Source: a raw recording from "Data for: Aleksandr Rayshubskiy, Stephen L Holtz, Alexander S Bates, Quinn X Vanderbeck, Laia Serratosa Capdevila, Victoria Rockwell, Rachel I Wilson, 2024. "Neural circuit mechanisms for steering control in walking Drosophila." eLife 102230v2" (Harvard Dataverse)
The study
The authors investigate neural circuits for steering in walking Drosophila. This part of the archive holds 177 two-photon trials of the central complex, from four experimental and four control flies.

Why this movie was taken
It is one trial of that collection, made apparently to image E-PG compass neurons while puffs are meant to activate P-EN1 neurons; controls lack the P-EN1 driver. Experimental fly 17, trial 16, living and presumably tethered on a ball. Inferred from file labels: GCaMP6f in E-PG neurons, ATP-gated channel P2X2 in P-EN1 neurons. Top: green, channel 1 (presumably GCaMP6f); magenta, red detector, source unknown. Bottom: green dF/F of the same field, black-red-yellow-white for 0 to 3.7, baseline each pixel's 20th percentile. 250 frames, 0.2421 s each, 0 to 60.5 s. Inferred puffs at 3.7, 18.5, 31.1 and 44.5 s; substance (presumably ATP), dose and site unrecorded. Each frame averages 3 volumes of 16 planes, so depths overlap. Smoothed, no motion correction: brain movement can change dF/F. Neuropil not named (possibly the ellipsoid body seen obliquely); scale and orientation unknown. Walking not shown.

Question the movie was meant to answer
How is the calcium signal distributed across the field over time, and does it change in level or position around the puffs?

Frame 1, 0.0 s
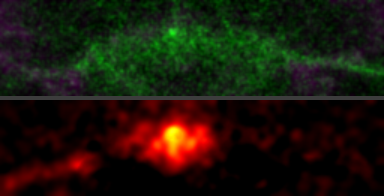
E-PG compass neurons appear to start the trial holding one local bump of activity, the form in which this network stores heading. In other work, E-PG dendrites tile the ellipsoid body in wedges, and local excitation with broad inhibition keeps one group of neighbouring wedges active. Their axons run to the protocerebral bridge and gall. P-EN1 neurons read E-PG output in the bridge together with turning signals, then project back to the ellipsoid body shifted by about one wedge, so unequal left and right P-EN1 drive rotates the bump as the fly turns. Here P2X2 should let puffed ATP, if that is the substance, depolarise P-EN1 neurons without a turn, testing whether they can move the heading estimate. The first puff is due at 3.7 s, so this frame is baseline.

GCaMP6f fills a broad arch of E-PG neuropil, yet high dF/F is confined to a patch near its middle while the flanks stay near baseline. A single peak fits the ellipsoid body better than the bridge, where paired peaks are expected (PMC5440168), though overlapping depths leave this open. A thin tract leaves each side; the fainter of the two is mildly raised while the brighter one is not. It may hold axons of active E-PG cells, but brain movement could produce the same signal.

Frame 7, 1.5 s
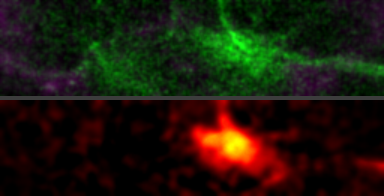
The E-PG bump has moved along the arch before any puff, so the network is updating its heading signal by itself. Activity near the middle wanes over the first 0.7 s, becomes weak and spread between the old and new sites at about 1.0 s, then regrows on one flank, where GCaMP6f is strong by 1.5 s while the old site is near baseline. The arch's outline stays largely in place after the first frame, so this is a change in which cells are active rather than brain movement.

A fine neurite rising from the old site dims and another at the new site brightens, probably E-PG axons bound for the bridge. Most likely a turn made P-EN1 drive unequal, though walking is not shown. The weak intermediate could be a fast sweep giving each wedge little time to accumulate calcium, or one bump fading as another forms.

The fainter tract I noted at 0.0 s, which leaves the opposite flank, lost its signal within one frame as the tissue shifted, so that was probably movement. The brighter tract leaves the flank that now carries the bump; I will call it the side tract, and it is mildly raised by 1.5 s.

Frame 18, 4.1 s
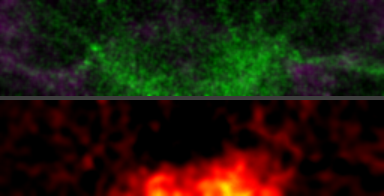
The E-PG network loses its visible bump, then becomes strongly active elsewhere around the first puff. The flank bump holds until about 2.4 s, then fades with its neurite. By 2.9 to 3.2 s both flanks are weakly active, and by 3.6 s almost nothing stands above baseline. That collapse precedes the inferred puff at 3.7 s, so P2X2 probably did not start it; a turn or a weakening bump could.

By 4.1 s, dF/F is high in a broad band joining the lower ends of the flanks, with two peaks, while the upper middle is dark. This fits ATP-driven P-EN1 neurons exciting a new set of E-PG wedges, with ring-wide inhibition suppressing the rest. A spontaneous bump arriving from outside the field would look similar, and one puff cannot separate them. Side-tract landmarks barely shift, arguing against sideways motion, though a depth shift remains possible. The "arch" is probably part of a ring cut off by the field edge, so the active region may extend beyond view.

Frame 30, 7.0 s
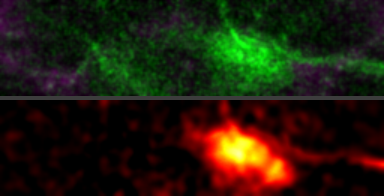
The E-PG network narrows its activity to the side-tract flank, nearly falls silent, then rebuilds a compact bump higher on that flank. The two peaks at 4.1 s give way by 4.4 s to a dominant one low on this flank, as expected if ring-wide inhibition lets one group of wedges win. GCaMP6f peaks there at 4.6 s, about 0.9 s after the inferred puff, then fades through 5.6 s to a faint remnant at 6.1 s. This fits a brief P-EN1 drive wearing off, though a bump leaving the field would look similar.

The remnant persists in the same flank, weakly favours its upper part by 6.6 s, and grows abruptly from 6.8 to 7.0 s while the other flank stays quiet. Recurrent excitation probably amplified that remnant, though a turn may have helped. The neurite above brightens too, consistent with bridge-bound E-PG axons. The side tract is also raised, possibly gall-bound axons, but it has shifted slightly, so movement may contribute. This bump reaches about two-thirds of the puff-time response across the field. It comes only 3 s after the puff, so it may be an aftermath of P-EN1 drive or spontaneous.

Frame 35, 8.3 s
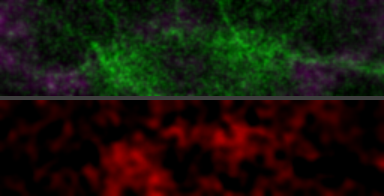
The E-PG network is losing its bump again, this time well after the inferred puff, and is left with weak activity on both sides of the ring. The bump weakens by 7.3 s and spreads toward the middle of the arch through 7.5 s, but then contracts to the wedges below the neurite rather than travelling on. It fades through 8.0 s, and by 8.3 s only a faint patch remains while the opposite flank rises to a similar low level.

Two weak sites also appeared around 1.0 s and 2.9 s, so this network probably passes through such states without a puff. With no strong peak, ring-wide inhibition may relax, allowing a rival group of wedges to become active. A turn could also be carrying the bump through the ring outside the field.

The bridge-bound neurite stays raised until 8.0 s, and the side tract fades with the bump while holding its position. That strengthens the reading of gall-bound E-PG axons over movement for this episode.

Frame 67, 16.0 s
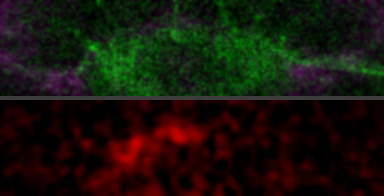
The E-PG network now carries only a modest, restless bump, with no inferred puff to drive it. By 8.5 s the low activity opposite the side tract has strengthened into a patch reaching the middle, and by 9.2 to 9.5 s it contracts onto the middle wedges. It slips back to the opposite flank at a low level from 9.7 to 11.2 s, reappears at the middle at 11.4 s, and has almost gone by 12.1 s. A moderate bump forms on the side-tract flank at 13.1 to 13.4 s, with its bridge-bound neurite, moves to the middle by 14.8 s, and by 16.0 s is weaker and shared between the middle and opposite flank.

The bump travels both ways, so alternating left and right turns, each tipping P-EN1 drive the other way, fit better than steady rotation, though walking is not shown. Its peaks stay below half of the one after the first puff. Low turning drive could explain this, since in other work blocking P-EN output leaves E-PG bumps weak and sporadic (PMC5440168); passage through the unseen part of the ring could also hide activity. Such spontaneous motion means that a change in position around a puff would not alone show a P2X2 effect.

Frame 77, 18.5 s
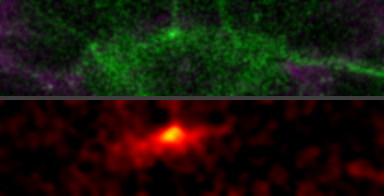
The E-PG bump swings from one flank to the other before settling at the middle of the arch as the second inferred puff falls due. From the middle and opposite flank at 16.0 s, activity moves onto the side-tract flank by 16.8 s and strengthens there at 17.3 s along with its neurite. It then travels back, spanning flank and middle at 17.7 s, favouring the middle by 18.0 s and reaching onto the opposite flank at 18.2 s. This continues the alternation of the previous seconds, as expected if left and right turns tip P-EN1 drive in turn.

By 18.5 s the middle wedges sharpen into a compact peak where the middle neurite meets the ring, the strongest since about 8 s, while the opposite flank quiets. Slower movement probably lets calcium build up there as inhibition suppresses neighbours. The bump had already reached this site before the puff, so its position is not evidence of a P2X2 effect. An early ATP contribution to the final rise cannot be excluded, because the exact puff timing is inferred.

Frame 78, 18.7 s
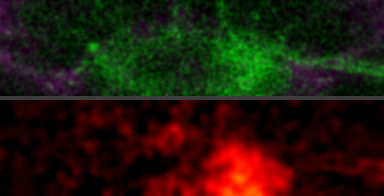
The E-PG network abruptly abandons the middle wedges and becomes active on the side-tract flank, within one frame of the inferred puff. The sharp peak at 18.5 s falls to a faint remnant as its neurite dims, while a broad territory rises from near baseline, strongest low on the flank and reaching the field edge. Earlier moves along the arch usually passed through visible intermediates over about half a second or more; here the wedges between show no comparable peak, so this looks more like a jump than a rotation.

This fits ATP-driven P-EN1 neurons igniting new E-PG wedges while ring-wide inhibition silences the old bump, as proposed at 4.1 s, when low flank activity also replaced a quiet upper middle. A fast spontaneous turn remains possible. Slight changes in the side tract suggest some movement, but it would hardly produce both changes. The 18.5 s peak now looks less likely to be an early ATP response.

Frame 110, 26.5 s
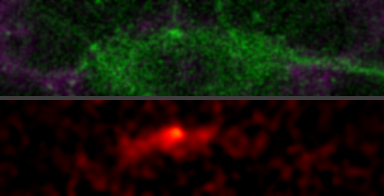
The E-PG bump that appeared at the puff grows very strong, then travels back to the wedges it left at 18.5 s. From 19.0 to 19.9 s dF/F exceeds the display range low on the side-tract flank, and activity there peaks about 0.9 s after the inferred puff. By 21.4 s activity lies higher, under that flank's neurite; it extends toward the middle at 22.6 s and is centred there, though weaker, by 23.3 to 23.8 s. The bump thus covers roughly a third of the ring in about 4 s through overlapping positions, which fits rotation, unlike the abrupt departure at 18.7 s.

The initial surge supports P-EN1 excitation of E-PG cells. The return probably reflects a turn correcting a displaced heading estimate, or visual input pulling the bump back; neither is shown. The side tract and bridge-bound neurite rise with the flank bump and fade after it, supporting axonal signals. Small beads near the tract's entry, also raised after the first puff, brighten with the surge and may be active neurites, though tissue movement could contribute.

The bump weakens by 25.3 s, returns briefly to the side-tract flank at 25.5 s, and by 26.5 s forms a small middle peak.

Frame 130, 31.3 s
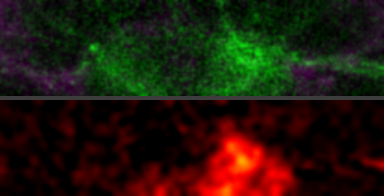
The E-PG network lets a weak middle bump fade, then ignites the side-tract flank around the third inferred puff. From 26.5 to 29.6 s the bump hovers near the middle wedges, spreading weakly toward the side-tract flank at 28.2 s and toward the opposite flank by 28.9 s, probably following small alternating turns. By 30.6 s only faint activity remains. At 31.3 s, about one frame after the puff, a broad, strong territory fills the side-tract flank down to the field edge.

This resembles the 18.7 s response, although a sharp peak preceded that one. Similar E-PG wedges recruited from different starting states suggest that ATP reaches a consistent subset of P-EN1 neurons, strengthening the case for P2X2 drive. A bump slipping off the opposite flank and returning through the unseen ring could still mimic it, since the fading began before the puff. The side tract has shifted slightly, so its patchy rise may be movement, but that would hardly explain the broad flank response.

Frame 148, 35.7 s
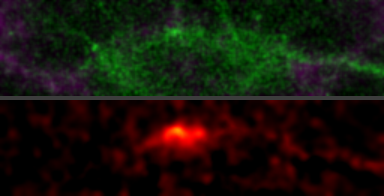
The E-PG network repeats its earlier puff sequence: a strong surge low on the side-tract flank, a dip, then a compact bump that returns to the middle. By 31.6 s, about 0.5 s after the inferred puff, dF/F exceeds the display range there; the surge peaks at about 31.8 s and falls through 33.3 s, probably as ATP-driven P-EN1 excitation wanes. By 34.3 s a compact, strong bump has formed higher on the flank, probably through recurrent excitation and ring-wide inhibition. It extends toward the middle by 35.0 s as the flank's neurite brightens, and only a weaker middle peak remains by 35.7 s.

The first puff was also followed by a low surge, a dip and a rebuilt bump higher on this flank, and the second by a surge and return to the middle, which strengthens the case for P2X2 drive. The bump has again returned near the middle, as expected if visual input or a corrective turn restores the heading estimate, though neither is shown.

Beads at the tract's entry reappear with the surge, as after the earlier puffs, favouring active neurites, although puff-linked movement could also repeat.

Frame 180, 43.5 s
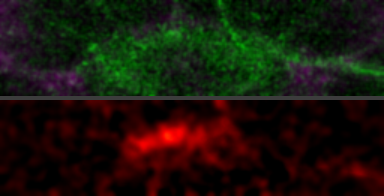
The E-PG bump keeps moving between puffs and is fading again as the fourth inferred puff approaches. It leaves the middle for the opposite flank at 36.2 to 36.4 s, swings back, and by 36.9 s grows strong and broad between the middle and side-tract flank. It stays there, mostly at the middle, until about 38.9 s, then moves to the opposite flank by 39.6 s. It retreats toward the middle as it fades at 40.3 s, almost nothing stands out at 40.6 to 40.8 s, and a moderate bump appears on the side-tract flank by 41.5 s. A strong two-peaked middle bump is back by 42.3 s; it weakens toward the opposite flank by 43.5 s. The fade and return both lie within view, so weakening of the bump fits better than rotation through the unseen ring.

Turns probably drive these shifts through unequal P-EN1 input, so the return at 35.7 s did not re-establish a fixed heading.

The side tract is raised at 36.9 and 38.4 s but quiet at 39.6 s. In other work, one ellipsoid-body bump feeds both sides of the bridge (PMC5440168), so left- and right-projecting E-PG cells mix around the ring and gall-bound axons should not follow one flank only; the tract may include local neurites, or weaker activity may be undetectable.

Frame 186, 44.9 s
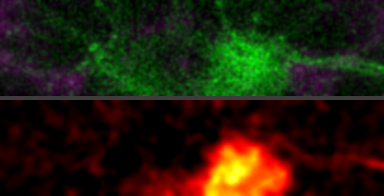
The E-PG network has let its middle bump nearly die, then reignites low on the side-tract flank around the fourth inferred puff. Activity first spreads weakly toward the opposite flank at 43.7 s, then fades to a faint middle remnant by 44.5 s. By 44.7 s a broad low response fills the side-tract flank, and one frame later it is strong and reaches the field edge, while the middle wedges go quiet. GCaMP6f itself brightens and landmarks hardly shift, so movement is an unlikely cause.

This is the fourth recruitment of the same low flank, counting the dominant peak at 4.6 s, and it strengthens the case that ATP-driven P-EN1 neurons excite a fixed set of E-PG wedges. The bump was last clearly seen on the side-tract flank before the first puff, at the middle before the second, and at the middle or opposite flank before the third and now the fourth. A turn of fixed size would not bring all of these to one site, though orienting to one particular heading after each puff could.

The flank's bridge-bound neurite stays dim, perhaps because the calcium is mainly dendritic or axonal signals lag.

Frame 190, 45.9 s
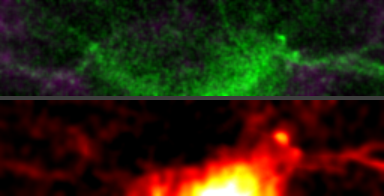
The E-PG response keeps building low on the side-tract flank, then shifts further down the ring as the upper flank wedges wane. It peaks at 45.4 s, about 0.9 s after the inferred puff, much as the earlier responses peaked 0.7 to 0.9 s after theirs. By 45.9 s it is strongest at the field edge and stretches beneath the quiet middle toward the base of the opposite flank. This band resembles that at 4.1 s and fits ATP-driven P-EN1 neurons pushing the bump into the unseen ring, though a turn could do the same.

The flank's bridge-bound neurite is still dim, so the axonal lag I suggested at 44.9 s is now unlikely. A separate bright point above the flank rises with this response, as after each earlier puff, so these wedges' axons may run there instead.

Beads near the tract's entry brighten too, the uppermost last, and the tract's branches rise from 45.4 s. That repeats earlier puffs and could mean E-PG neurites activating late, but a fainter rise in the opposite tract leaves a depth shift possible.

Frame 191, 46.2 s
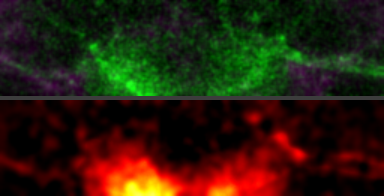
The E-PG bump crosses the lower ring within one frame, from the side-tract flank to the base of the opposite flank. GCaMP6f there brightens to a strong peak, while the side-tract flank falls from the top of the scale to a smaller remnant near the field edge. That remnant may be calcium that has not yet cleared from newly silenced wedges, so the two peaks need not be two bumps. The weak band beneath the middle at 45.9 s already reached this side, and the upper middle stays quiet, so fast rotation through the lower ring fits, although a jump is possible. Landmarks on both flanks stay in place, arguing against sideways movement.

After each of the first three puffs the bump instead moved up the side-tract flank toward the middle. The recruited site is therefore more consistent than the path afterwards, probably because turning or visual input, neither shown, takes over as ATP-driven P-EN1 excitation wanes.

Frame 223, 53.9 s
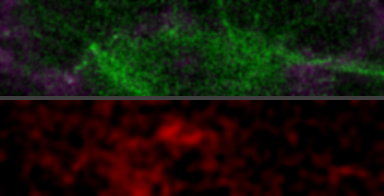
The E-PG network settles into one strong bump on the flank opposite the side tract, holds it for about 4 s, then lets it weaken. The side-tract flank is at baseline by 46.9 s, supporting the idea that its remnant at 46.2 s was uncleared calcium rather than a second bump. The bump rises higher on the opposite flank by 47.4 s and stays strong until about 49.8 s. Recurrent excitation between E-PG and P-EN cells, with inhibition elsewhere, could sustain this state after ATP-driven excitation has ended; in other work, blocking P-EN output leaves the bump weak and sporadic (PMC5440168). At 48.8 s, over 4 s after the inferred puff, dF/F still rivals the puff-time peak, but this activity runs on unbroken from the puff response, so it is not an independent spontaneous bump.

The bump weakens from 50.1 s, lying nearer the field edge, and is almost gone by 51.3 s. It recovers abruptly on the same flank at 52.2 to 52.5 s, consistent with a brief excursion into the unseen ring or a fade and recovery. By 53.9 s only a faint upper-middle patch and flank traces remain.

The outer part of the side tract stays raised from 47.4 to 50.1 s without activity in its own flank, and dims with the opposite-flank bump. Its inner part beside the ring is near baseline, so the signal probably belongs to axons joining from another depth, which favours gall-bound axons over local neurites.

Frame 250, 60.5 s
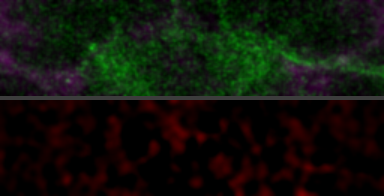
The E-PG network brings its bump back to the middle wedges, keeps it weak, then ends the trial with no clear peak. Activity leans toward the side-tract flank at 54.9 s, strengthens at the middle by 56.1 s with a slight rise in the neurite above, and leans toward that flank again at 57.3 s, probably following small alternating turns. By 58.3 s only a diffuse trace remains low on the opposite flank, and at 59.3 and 60.5 s little exceeds background fluctuation.

The bump is already weak while fully in view, so the quiet phases need not all be passage through the unseen ring. In other work, E-PG bumps change in amplitude with turning speed and strengthen when flies become more active (PMC5440168), so the fly may have paused. GCaMP6f in the ring stays near its starting level until about 55 s and then dims as the bump fades, which is not the steady loss expected from bleaching.

Across the trial, the bump moved and faded without puffs, but all four puffs were followed within a second by the strongest activity low on the side-tract flank. This supports P-EN1 drive, though controls must exclude puff-evoked turning.

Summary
E-PG neurons in what is probably the ellipsoid body carry a local bump of calcium activity. In other work, recurrent excitation that includes P-EN neurons, with broad inhibition, sustains this bump as a heading signal, and unequal left and right P-EN drive rotates it during turns (PMC5440168). Here the bump began at the middle wedges (0.0 s), moved to the side-tract flank by 1.5 s and nearly vanished by 3.6 s. Between puffs it stayed smaller, swung both ways between the flanks and faded several times (8.5 to 18.2, 24.5 to 30.9, 36.2 to 43.5 s).

Each inferred puff was followed within one or two frames by new activity low in the ring (3.9 to 4.1, 18.7, 31.3, 44.7 s). In all four cases a strong peak formed low on the side-tract flank, reaching its maximum 0.7 to 0.9 s after the puff, as expected if ATP-driven P-EN1 neurons excite E-PG wedges. The bump then moved up that flank toward the middle after the first three puffs (7.0 to 7.5, by 23.8, by 35.7 s), but crossed to the opposite flank after the fourth (46.2 s). It held there until about 49.8 s, and the trial ended with no clear peak (60.5 s).

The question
Largely answered for distribution and timing, but not for cause. Calcium is mostly one local peak that moves around the visible ring, with quiet or two-site phases (0.0, 8.3, 26.5, 60.5 s). Around every inferred puff its level rises and its position changes. All four puffs recruit largely overlapping wedges low on the side-tract flank (4.6, 19.4, 31.8, 45.4 s), although the first begins as a two-peaked low band (4.1 s). The clearest position change is 18.5 to 18.7 s. The puff peaks exceed any bump more than a few seconds from a puff; the strong activity at 48.8 s runs on from the fourth response.

Another trial of this fly shows the same low-flank surge after all three of its puffs. In one control fly, activity low in the ring was also present within a second of about four of nine puffs, though not clearly more often than chance; a second control showed no consistent rise. The cause therefore stays open: puff-evoked turning could contribute, the bump was fading before three of the puffs, puff timing is inferred, part of the ring may be unseen, and walking is not shown.

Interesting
1. The recruited site was consistent from different starting positions, but the later path was not (7.0 to 7.5, 19.9 to 23.8, 32.1 to 35.7, 45.9 to 47.4 s). P-EN1 drive may set where activity starts, while turning or vision decides where it goes. Confidence is moderate. Test by aligning walking and visual cues to puffs, and comparing puffs from matched bump positions in experimental and control flies.

2. The bump nearly disappeared at 3.6, 12.1, 31.1, 40.8 and 60.5 s, and faded in full view before the last two. The network may lose its peak when the fly pauses, or the bump may leave the field. Confidence is low. Test by imaging the whole ring with motion correction, a stable reference fluorophore and walking records.

3. The outer side tract stayed raised from 47.4 to 50.1 s while its own flank was quiet, and dimmed with the opposite-flank bump. It may carry gall-bound E-PG axons serving other wedges. Confidence is low to moderate, since depth shifts remain possible. Test by labelling single E-PG cells and imaging the tract, ring and gall together.

